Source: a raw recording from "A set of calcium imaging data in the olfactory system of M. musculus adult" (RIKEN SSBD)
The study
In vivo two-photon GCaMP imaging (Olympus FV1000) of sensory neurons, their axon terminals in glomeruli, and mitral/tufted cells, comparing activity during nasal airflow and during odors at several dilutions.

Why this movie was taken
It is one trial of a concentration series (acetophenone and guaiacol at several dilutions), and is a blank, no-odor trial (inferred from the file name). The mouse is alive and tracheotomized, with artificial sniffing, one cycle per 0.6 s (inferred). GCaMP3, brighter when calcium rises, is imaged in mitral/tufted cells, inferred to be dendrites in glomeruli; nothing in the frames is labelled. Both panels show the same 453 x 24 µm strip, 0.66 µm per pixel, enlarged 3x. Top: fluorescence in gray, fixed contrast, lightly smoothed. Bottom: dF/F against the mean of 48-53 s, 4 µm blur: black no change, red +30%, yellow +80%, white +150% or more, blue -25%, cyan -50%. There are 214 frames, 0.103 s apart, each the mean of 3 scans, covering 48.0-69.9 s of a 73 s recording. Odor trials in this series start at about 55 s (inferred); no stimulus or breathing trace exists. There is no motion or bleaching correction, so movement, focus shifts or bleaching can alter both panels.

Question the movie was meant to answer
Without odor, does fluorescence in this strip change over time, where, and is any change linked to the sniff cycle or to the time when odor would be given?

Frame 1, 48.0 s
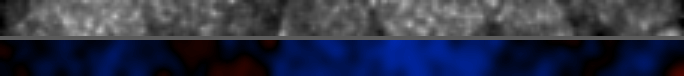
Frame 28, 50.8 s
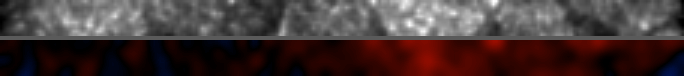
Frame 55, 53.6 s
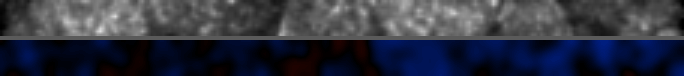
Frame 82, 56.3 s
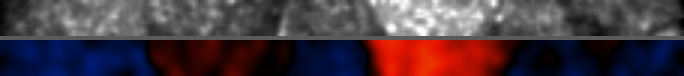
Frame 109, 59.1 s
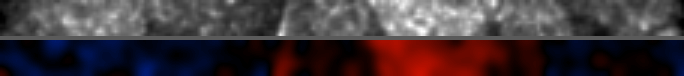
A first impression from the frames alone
Sniff swing stays near 20 points while the tonic level moves from about +37% to -14%. The peak-to-trough swing was about 23 points before the event, 20-26 during it, 17-20 in the undershoot and about 20 at the end, although the cycle average moved by about 50 points. Phasic and tonic signals therefore add rather than multiply. A focus change that scales brightness should give larger swings when the glomerulus is bright and smaller ones when it is dim. A supralinear indicator such as GCaMP3 might also be expected to enlarge the swing at higher calcium. Inference: sniff-paced and tonic drive may reach different dendrites, cell types or receptor axons, or inhibition may hold the phasic gain steady.

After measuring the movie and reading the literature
Sniff-paced signal follows tonic level along a curve
In one patch of a living mouse's smell centre, the flicker paced by each artificial sniff changed less than the slow signal beneath it but was not constant: it shrank when the slow level fell, and in three odor trials of the same strip it nearly vanished, which even a fixed-size sniff input could produce if the cells or the calcium dye respond along a curve.

The decisive test of mechanism cannot be run: nothing here separates the cells' own curve from that of GCaMP3. What can be settled is whether the sniff swing is constant. It is not.

Mitral and tufted cell dendrites in this strip brighten with each artificial sniff. At about 55.2 s in this blank trial the large central glomerulus jumps to about +37% on cycle average, decays over six seconds and undershoots to -14%. The first reader noticed that the sniff swing stayed near 20 points, and proposed that phasic and tonic signals add.

The numbers are right: 22.5 points before, 26.5 then 23.9 during, 18.3 in the undershoot, 20.0 late. Swing changes far less than the mean. But its slope on the mean is 0.27 (95% 0.20-0.44, non-overlapping windows), where synthetic constant swing gives 0.011±0.031 even after the movie's 3-scan averaging. The slope interval is above zero for this glomerulus in 4 of 5 trials, and in 24 of 30 glomerulus-trials. The failures include guaiacol 1:8100 here and glomerulus '2' in both guaiacol trials.

In both acetophenone trials this glomerulus falls to about -31% and its swing drops from 21 points to one or two, while a neighbour keeps swinging. In guaiacol 1:2700 swing rises to 30, then falls to 4 in a deep undershoot. A curve fitted to four trials predicts the fifth better than a constant in 5 of 5, though barely for guaiacol 1:8100.

This does not refute addition at its source. A fixed sniff drive added to a tonic drive and passed through a Hill curve of exponent about 2 fits all five trials as well as a free curve (error 0.0162 against 0.0177). So fluorescence does not add, while drive or calcium might. Against one static curve, swing is small just after guaiacol offset at higher means, and in guaiacol 1:8100 it is lower during odor (21.5 against 25.7) with no change in mean. Real gain changes therefore remain possible. That the two drives reach different dendrites or receptor axons is untested.

Display, averaging, in-plane motion and repeated frames do not explain the relation; axial focus is unchecked. The floor near -30% may include background light, since detector offset was not removed.

The presumed source paper was not reached. The nearest opened paper, PMC8059884, already shows that respiratory coupling of a glomerulus depends on the odorant. What is left is a measured curve in one glomerulus of one mouse.

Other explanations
1. Constant swing in fluorescence (first reader, literal form): under 5%. For: swing changes only +18% to -19% over a 50-point move of the mean in the blank. Against: main slope interval excludes zero and swing collapses in three trials.

2. Real gain change by circuit inhibition, adaptation or sensory input: about 30%. For: off-curve points after guaiacol offset; lower event swing in guaiacol 1:8100 at unchanged mean; glomerulus '2'. Against: a fixed drive through a static curve already fits. Odor can also alter the sniff drive itself; not testable here.

3. Indicator nonlinearity alone (part of the best guess): a GCaMP3-like Hill exponent fits (the usual value of 2-3 is established knowledge, not read here). It cannot be separated from cell threshold without a linear indicator or voltage. Another glomerulus reaching window means of +127% shows no general ceiling near +35%, but is different tissue.

4. Proportional scaling: about 10%. Above a -33% floor it fails in the blank (AIC -180 against -273). Proportional to raw F it ties with a line in the blank and guaiacol 1:8100, but fails in guaiacol 1:2700 and both acetophenone trials.

5. Focus or movement: under 5%. Glomeruli change independently and in-plane shifts are tiny; axial focus is untested.

6. Slow drift: partial contributor (-0.0017±0.0005 per s in the blank).

7. Out-of-focus light: would set the floor and dilute dF/F, but would not alone remove the swing.

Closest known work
Nearest: PMC8059884 (passages opened). The same glomerulus can be strongly respiration-coupled for one odorant and purely tonic for another; suppressive calcium responses accompany suppressed glutamate. Same: coupling depends on odor and drive. Differs: glutamate sensor, awake mice for that result, no swing-versus-level curve seen in the passages. What is left as new: only the measured curve in one glomerulus.

PMC3432043 (passages opened): rat intracellular recordings; slow respiratory oscillations depend on excitability state and input strength. Differs: membrane voltage, and hyperpolarization increased the share of oscillating cells, opposite in sign to the calcium result here.

PMC7378796 (passages opened): odor-free sniff-locking in sensory, mitral and tufted signals. Differs: no test of amplitude against tonic level seen.

PMC6597857 (passages opened): artificial inhalation; detecting suppression with GCaMP6f depended on baseline activity. Same: a floor limits what is seen.

PMC3610170 (passages opened): sniff-locked population calcium without odor. Differs: no phasic/tonic separation seen.

PMC11908152 (passages opened): suppression and non-monotonic concentration responses in mitral/tufted glomeruli. Differs: no sniff-cycle amplitude seen.

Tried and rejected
Constant swing rejected by cycle fits checked on synthetic data. Three-scan averaging rejected as the cause: simulated constant swing stays at slope 0.011±0.031. Proportional scaling above the floor rejected in the blank. Motion and duplicate frames rejected. Pixel-brightness dependence absent. Stopped sniffing rejected by neighbouring glomeruli. My first conclusion, that underlying addition is excluded, was withdrawn after the Hill model fitted. Grey-panel dF/F was not used for absolute values: its raised black level inflates changes about 1.5-1.7 times here. Cannot be run: linear indicator, calcium-insensitive reference, axial focus, sniff trace, repeats, other mice, separated cell types. Ten searches did not return the presumed source paper.

